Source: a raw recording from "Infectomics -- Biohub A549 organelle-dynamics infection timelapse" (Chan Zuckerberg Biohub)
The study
Live A549 human lung adenocarcinoma cells carrying fluorescent reporters are imaged on a light-sheet and label-free microscope. With this marker the archive holds 45 fields given dengue virus (MOI 5) and 9 uninfected control fields, to follow organelle dynamics during infection.

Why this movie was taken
It is one of the dengue fields (MOI 5), not chosen for what it shows, so it may be uneventful. Left panel: fluorescence, green = G3BP1 (cytosolic; gathers in stress granules), magenta = pAL40, a viral infection reporter. From general knowledge, not the record, such flavivirus sensors are anchored in the endoplasmic reticulum and move into the nucleus once cut by the viral protease. Right panel: label-free phase of the same field, one plane. 67 frames, 30 min apart, from 5 h to 38 h after infection (taking the archive's 'hours post perturbation' as the first frame); 0.227 µm per pixel. Virus was added before the first frame. Fluorescence is a projection that may not span the cells' whole depth, shown with gamma 0.7 and fixed contrast; the brightest parts can saturate. Bleaching, drift and focus are uncorrected. Fields of one well can overlap.

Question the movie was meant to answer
Do the distributions of G3BP1 and the infection reporter, and the cells' shape and number, change over time after exposure to dengue virus, and if so when and in which cells?

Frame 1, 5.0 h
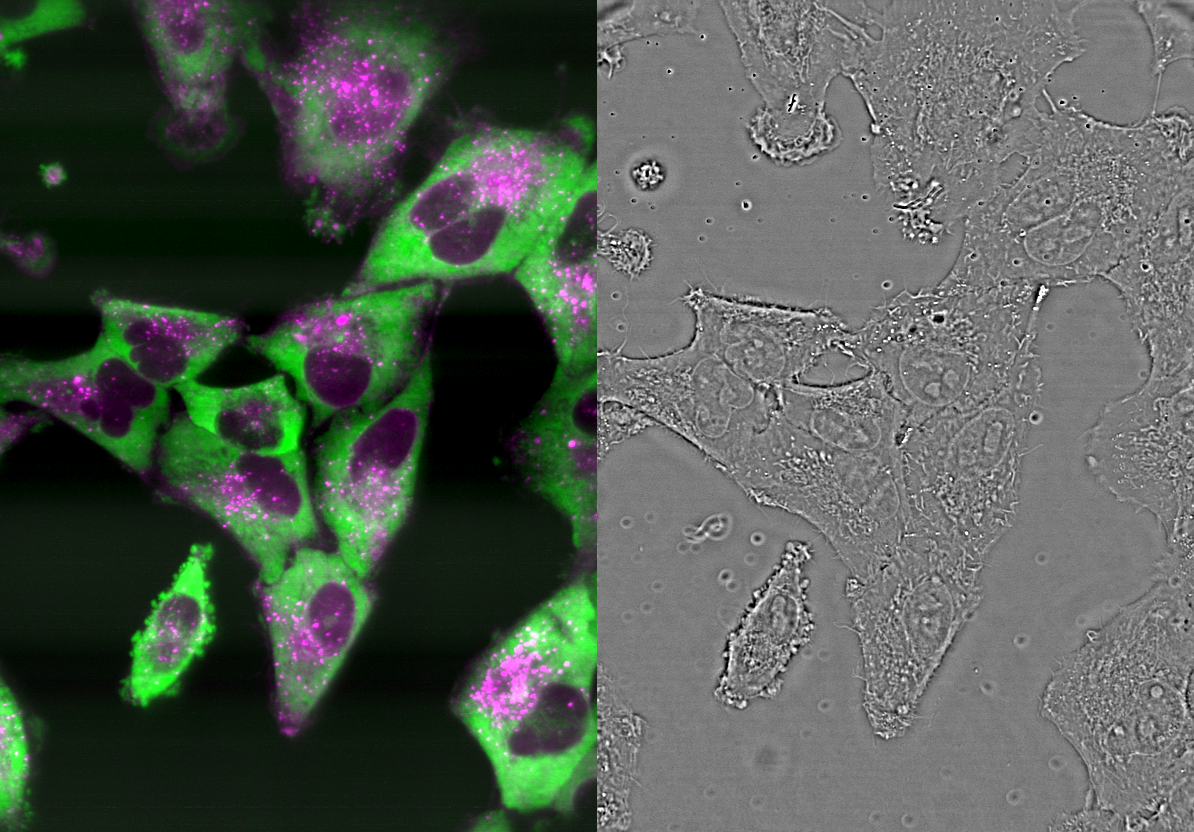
These A549 lung epithelial cells have taken up dengue virus or are doing so, but at 5 h neither reporter shows a clear response. Dengue enters by endocytosis, and its RNA is translated at the endoplasmic reticulum into a polyprotein that the viral NS2B-NS3 protease helps cut. If pAL40 works like similar sensors, that cleavage would release it from the ER into the nucleus. G3BP1 is an RNA-binding protein that condenses with stalled mRNAs into stress granules when translation initiation is blocked; in other work, flaviviruses often suppress this response.

G3BP1 is still spread through the cytosol and excluded from the nuclei, with no distinct granules, so there is no sign of a stress-granule response. pAL40 sits mainly in puncta clustered beside the nuclei, while the nuclei carry only a dim haze, so its cleavage is not evident. The puncta look more like vesicles than an ER network, and are probably reporter collected in lysosomes or autofluorescent material.

Most cells are spread and attached in small islands, with intact nuclei and nucleoli in phase; some have paired or lobed nuclei. One isolated cell is narrow, with a blebbed edge and concentrated G3BP1, suggesting it has retracted, although so early this need not be viral.

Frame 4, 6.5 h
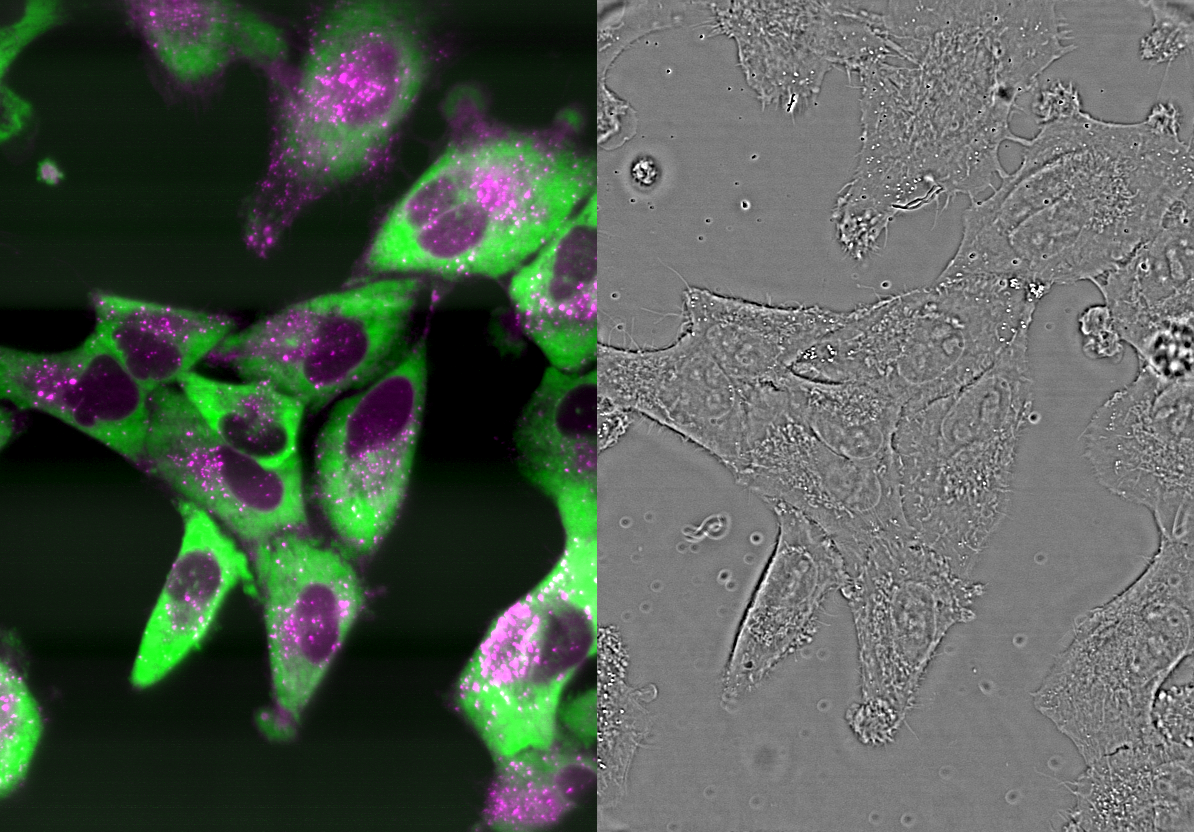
The isolated cell next to the island has recovered and re-spread: it stays covered in blebs through 5.5 h, has a smooth edge by 6.0 h, and by 6.5 h is broader and touches the island. Blebs form where membrane lifts off the actin cortex, so the cell has probably rebuilt its cortex and adhesions. Re-spreading after division could look similar, but no division was seen. Its recovery argues against early death from the virus.

The other cells keep moving normally, extending and withdrawing ruffled lobes, and two island neighbours have largely closed the gap between them.

G3BP1 remains diffuse and cytosolic. Some small bright spots coincide with pAL40 puncta, which fits lysosomal or autofluorescent vesicles better than stress granules. pAL40 stays in perinuclear puncta, with only faint nuclear haze, so protease activity is still not evident, probably because little viral protein has yet been made.

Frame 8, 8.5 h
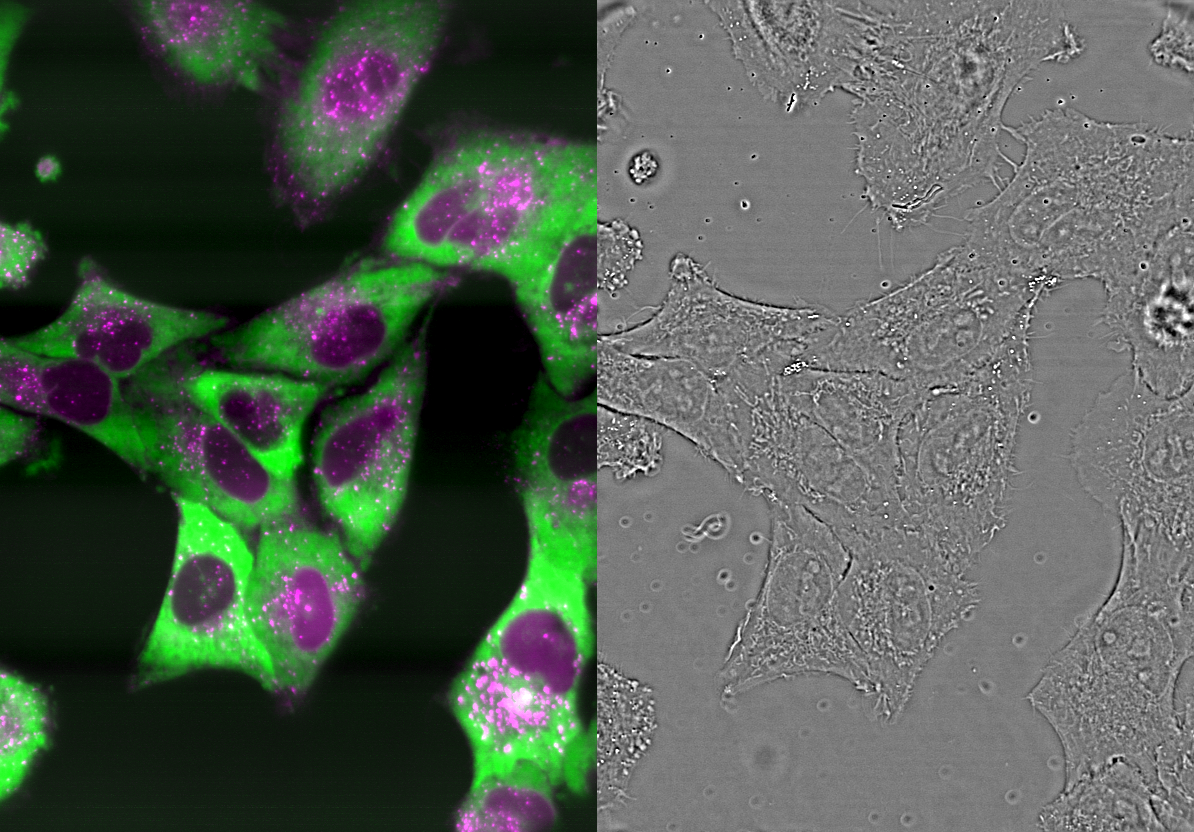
The viral protease may now be active in the lower cell of the island, beside the one that re-spread. Its nucleus fills with an even pAL40 signal that rises step by step from about 7.0 h and is clearly above that of most neighbours by 8.5 h. The smooth rise inside the nuclear outline, separate from the puncta, is what a cleaved, imported reporter would look like. The puncta-rich cell across the gap shows a weaker nuclear increase at 8.0-8.5 h, but puncta lying over its nucleus earlier and its changing position make this less certain. Nearby nuclei stay dim, arguing against a field-wide brightness change. Such cell-to-cell differences would fit unequal viral entry or translation, though focus or nuclear shape could contribute.

G3BP1 stays diffuse in both cells, so the possible cleavage comes without stress granules. The re-spread cell keeps flattening and now forms a broad contact with its neighbour, so both still look healthy and adherent.

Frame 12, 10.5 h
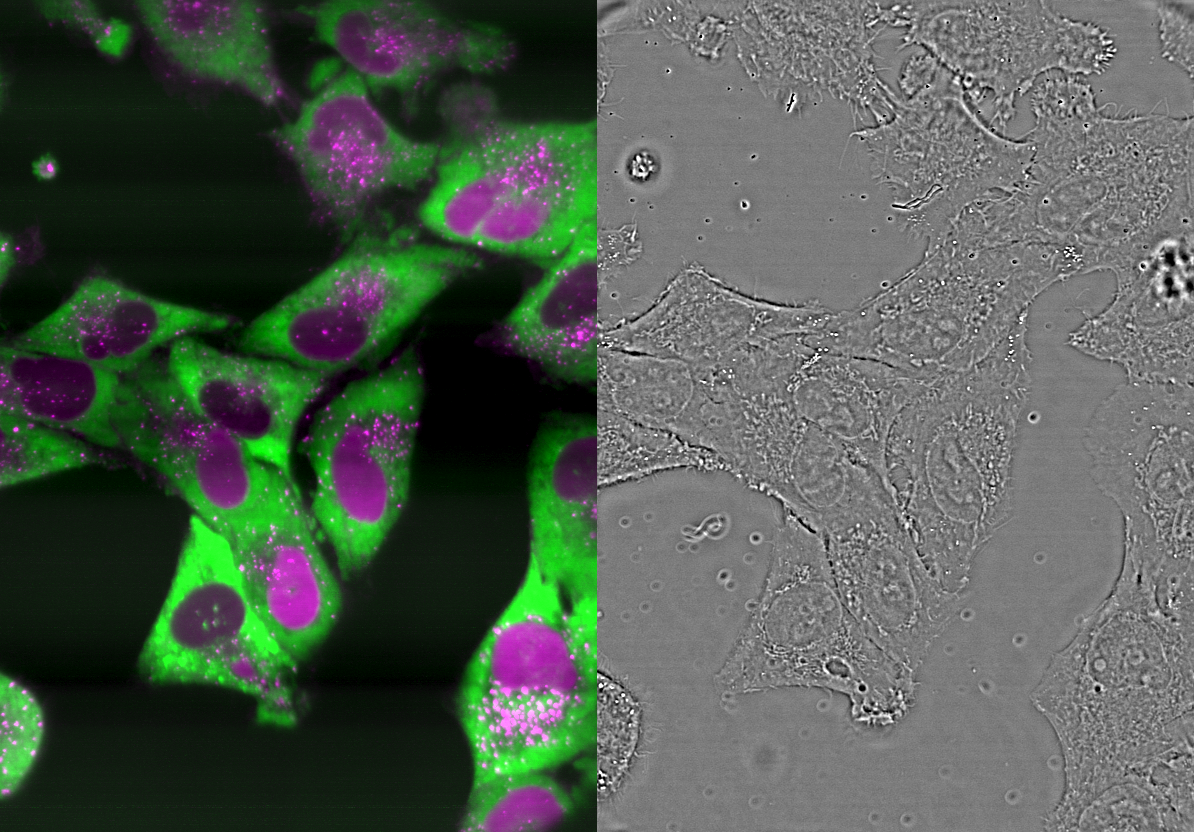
The viral protease now appears active in several more cells. pAL40 keeps accumulating in the nucleus of the lower island cell and rises strongly in the puncta-rich cell across the gap, resolving the earlier doubt about it. Weaker, progressive nuclear rises follow in the elongated cell at the island's edge, its central neighbour and the binucleate cell above, whose two nuclei brighten together, as expected if they share one cytoplasm. Adjacent nuclei stay dim, so infection probably advances on a different schedule in each cell. G3BP1 remains diffuse in the responding cells, without clear stress granules.

Infection has not stopped division across the field: an upper cell rounds up at 9.0 h, held by retraction fibres, becomes two daughters by 9.5 h and re-spreads by 10.5 h. The lower daughter's nucleus carries moderate pAL40, but this is weak evidence of cleavage, since nuclear envelope breakdown could let reporter mix with the chromatin space.

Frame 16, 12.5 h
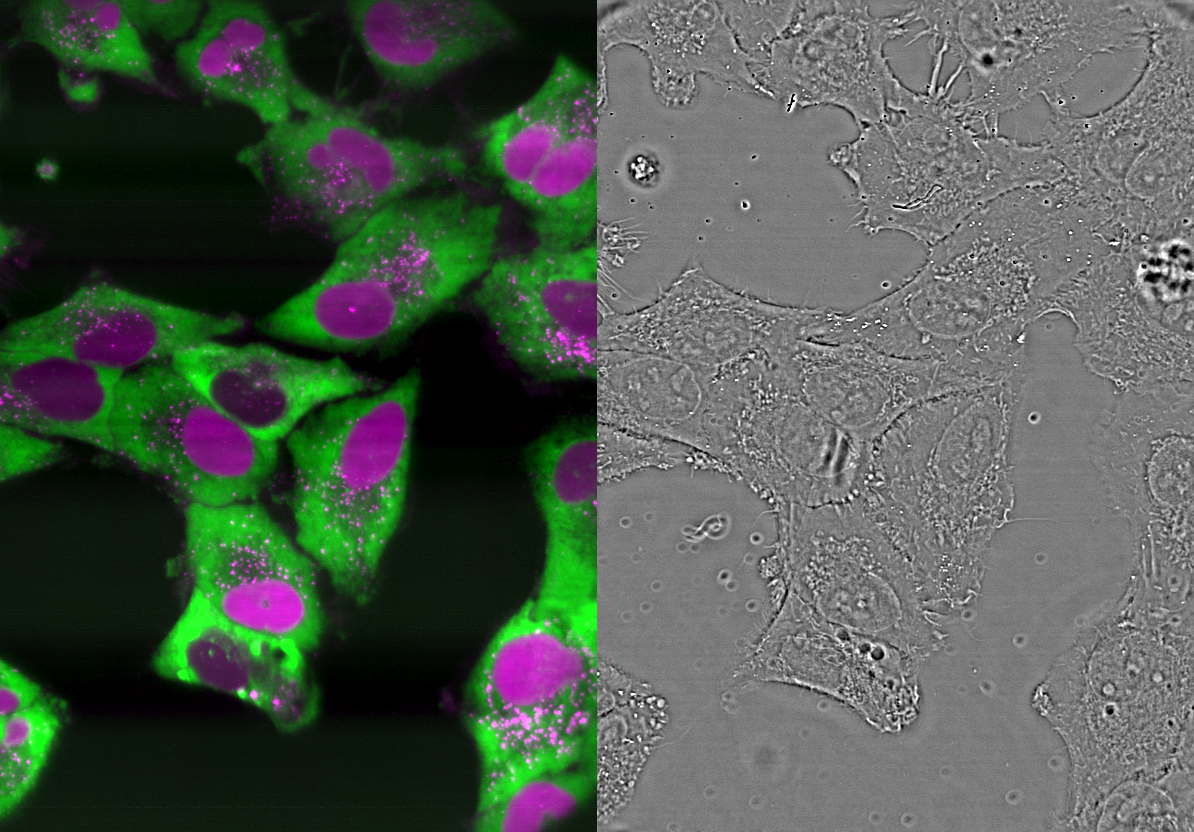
G3BP1 condenses first in the re-spread cell, the one whose nucleus stays dimmest for pAL40. Clusters appear around its nucleus at about 11.0 h, and by 12.0-12.5 h they are large, rounded and bright, mostly without matching pAL40, which makes them the first plausible stress granules. Since viral protease activity is not evident there, the trigger may be a signal from neighbours or local stress. This cell also carries much G3BP1, and excess G3BP1 alone can drive granule assembly [PMC13036192]. G3BP1-excluding vacuoles, possibly macropinosomes, enlarge behind its ruffling edge from 11.0 to 12.0 h.

The viral protease probably becomes active in the broad cell between the island and the binucleate cell: its nucleus is dim through about 11.5 h, then fills evenly with pAL40. The central, elongated and binucleate cells go on accumulating it, as expected if import exceeds loss, while the small wedged cell stays dim, arguing against a general brightness rise.

Division continues: a top cell rounds up at 11.0 h and two daughters are re-spreading by 11.5 h. One has a lobed, pAL40-positive nucleus, though mitotic mixing makes that weak evidence of cleavage.

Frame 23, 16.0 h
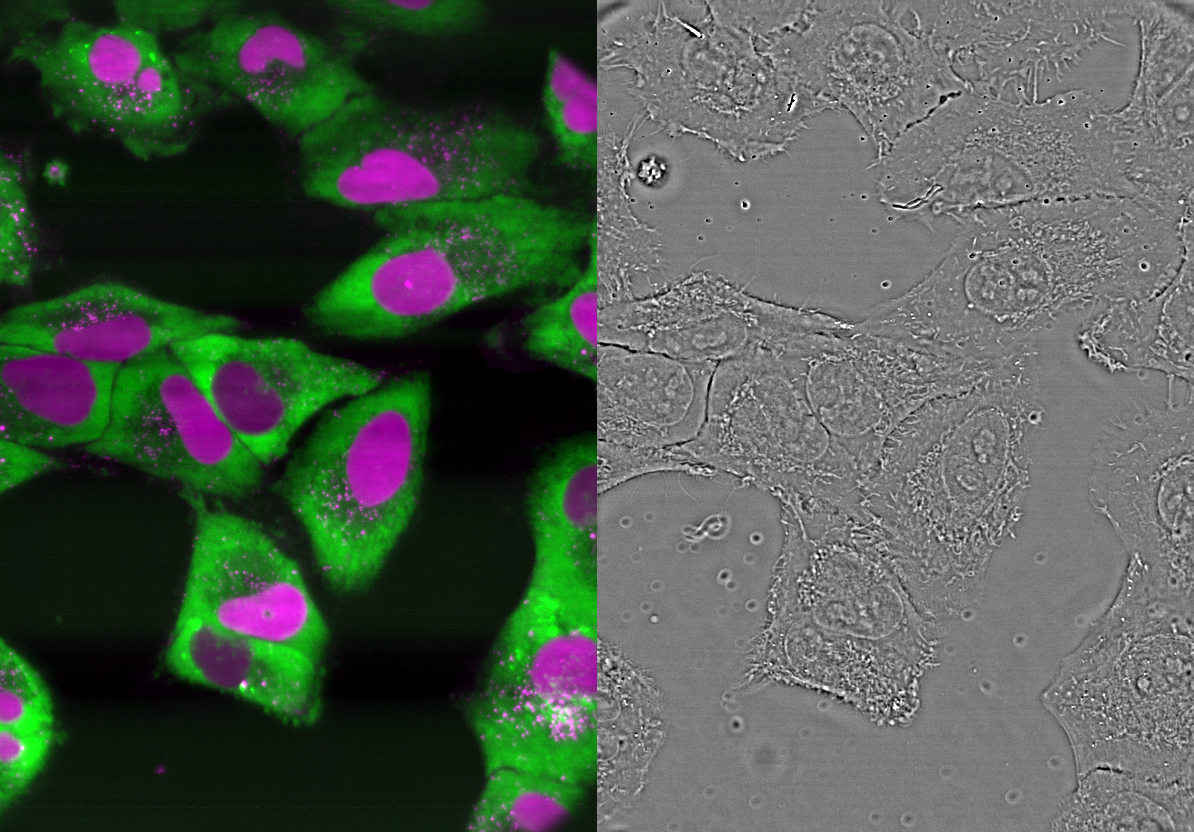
The viral protease now appears active in most cells, including late responders. The small wedged cell, until now a dim comparison, gains a smooth nuclear pAL40 signal from about 14.0 h, though it stays below its neighbours; the two cells at the island's left brighten gradually too. The upper cell with the lobed nucleus rises sharply between about 14.0 and 16.0 h. If it is one of the recent daughters, a rise this long after division favours cleavage over mitotic mixing. The re-spread cell and one at the right margin remain relatively dim, so a uniform brightness rise is unlikely.

G3BP1 condensation proves reversible in the re-spread cell. Its large granules ring the nucleus at 13.5 h, without matching pAL40, then shrink and are nearly gone by 16.0 h, as the vacuoles also vanish by about 14.0 h; neither lastingly harms the cell. At 16.0 h a top cell with a satellite nuclear body and strong nuclear pAL40 forms a few small perinuclear granules, so condensation is not confined to dim cells.

Elsewhere G3BP1 stays diffuse. In the puncta-rich cell, signal in its channel joins the pAL40 cluster beside the nucleus from about 15.0 h; lysosomal clustering or overlap seems likelier than stress granules. The cells remain spread and motile, without evident death.

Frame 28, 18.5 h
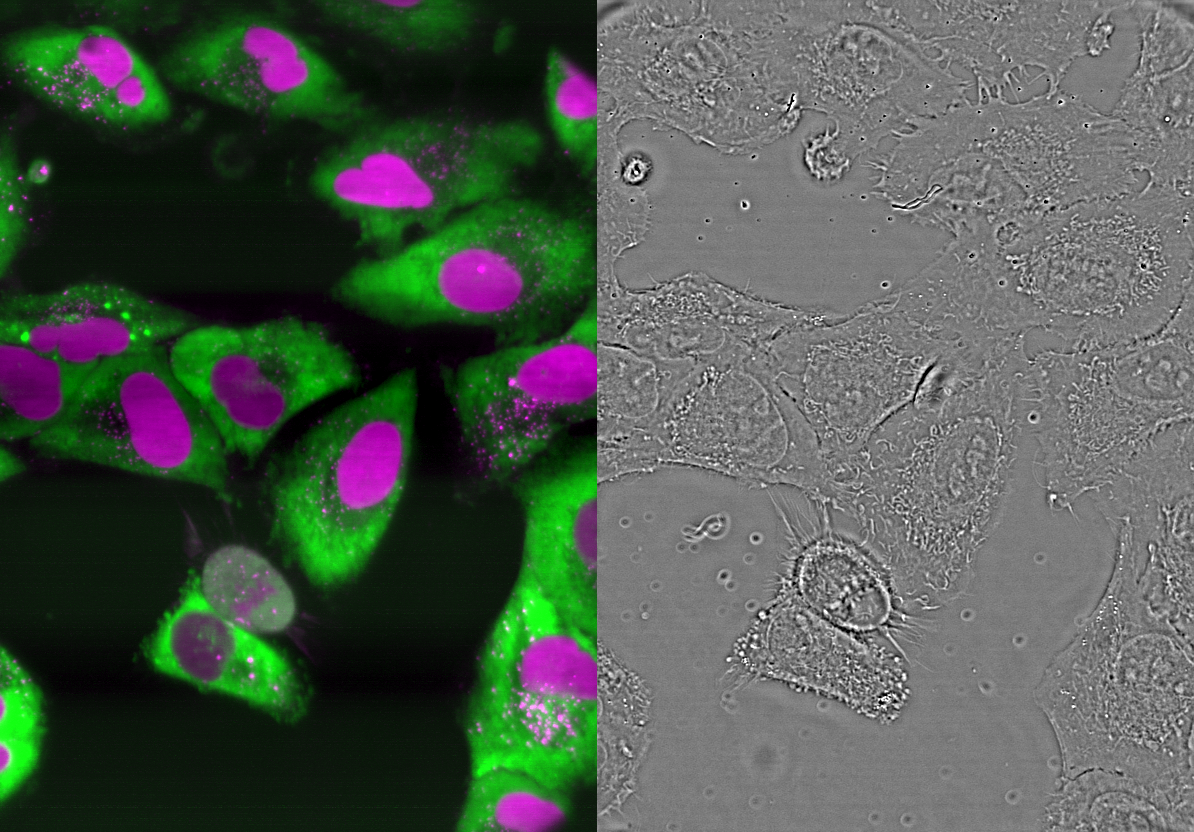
The lower island cell, the first with strong nuclear pAL40, has entered mitosis, so apparent protease activity has not stopped its cell cycle. It is still spread at 18.0 h; by 18.5 h it is rounded, smooth-edged and held by retraction fibres, which fits mitosis better than death. Its nuclear envelope has evidently broken down: pAL40 has lost its nuclear boundary and mixes with G3BP1 through the cell. A central patch richer in pAL40 and poorer in G3BP1 probably marks the chromosomes.

G3BP1 condensation passes to another cell. The top cell's small granules are gone by 17.0 h, an episode of only about an hour, while in the upper of the two cells at the island's left spots appear around the nucleus by 17.0 h and persist, becoming larger and brighter by 18.5 h, as growing or fusing condensates would. Most lack matching pAL40, arguing against lysosomal overlap. Blocked translation initiation, perhaps from viral RNA sensing, could cause this, but its neighbours keep G3BP1 diffuse despite equal or stronger nuclear pAL40, so cleavage alone does not predict the response.

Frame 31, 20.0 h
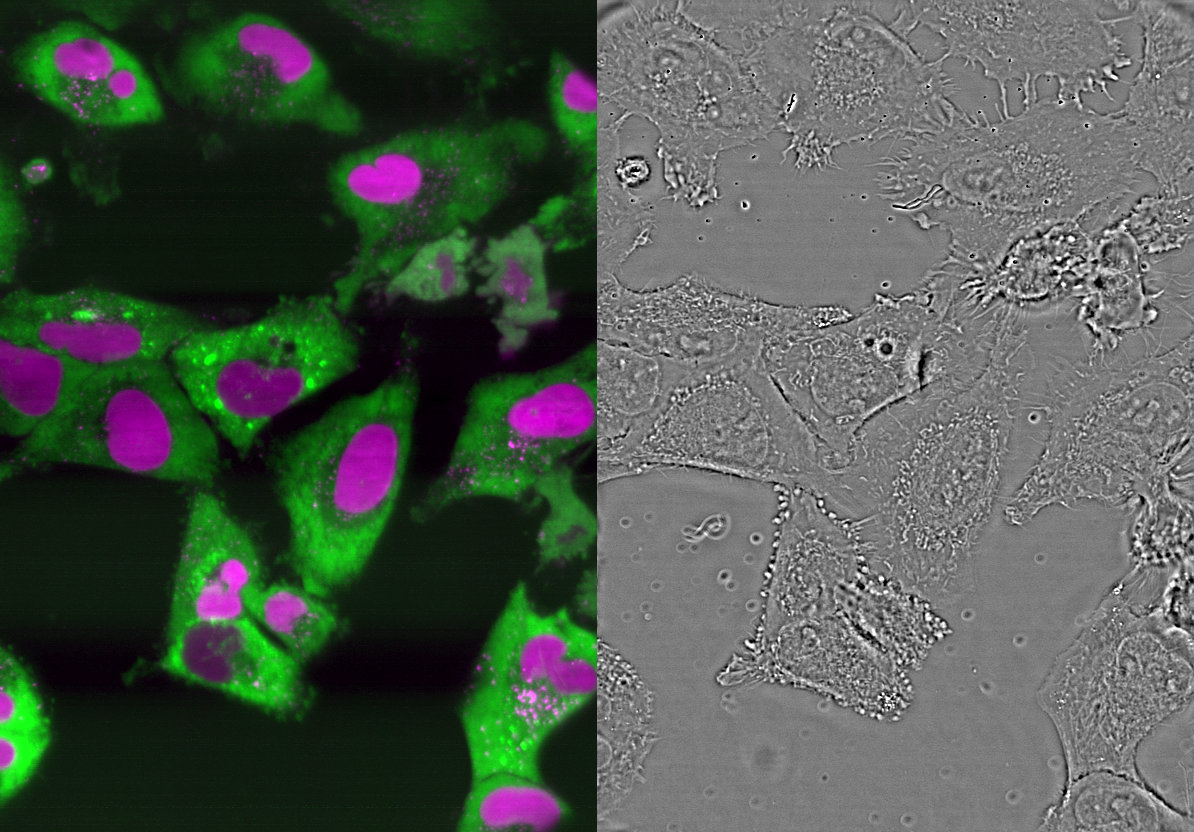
The lower island cell completes mitosis despite its apparent protease activity. By 19.0 h its pAL40-rich central patch has split between two daughters, confirming that it marked the chromosomes. By 19.5 h pAL40 is concentrated in both new nuclei, probably because soluble reporter is re-imported once the envelopes re-form. One daughter's nucleus is lobed by 20.0 h, perhaps from imperfect chromosome segregation, though such nuclei were common here early on. Two more cells follow: the broad pAL40-positive cell above the island is in mitosis at 19.5 h and split by 20.0 h, and a right-margin cell loses its nuclear pAL40 boundary and appears to be dividing.

G3BP1 condenses in the small wedged cell too. It is almost diffuse at 19.0 h, but distinct perinuclear granules appear by 19.5 h and persist, with G3BP1-excluding vacuoles by 20.0 h. Its nuclear pAL40 remains relatively weak, so granules again do not track cleavage. The large spots of the granule-bearing cell at the island's left become fewer, suggesting reversible stress granules, although focus could contribute.

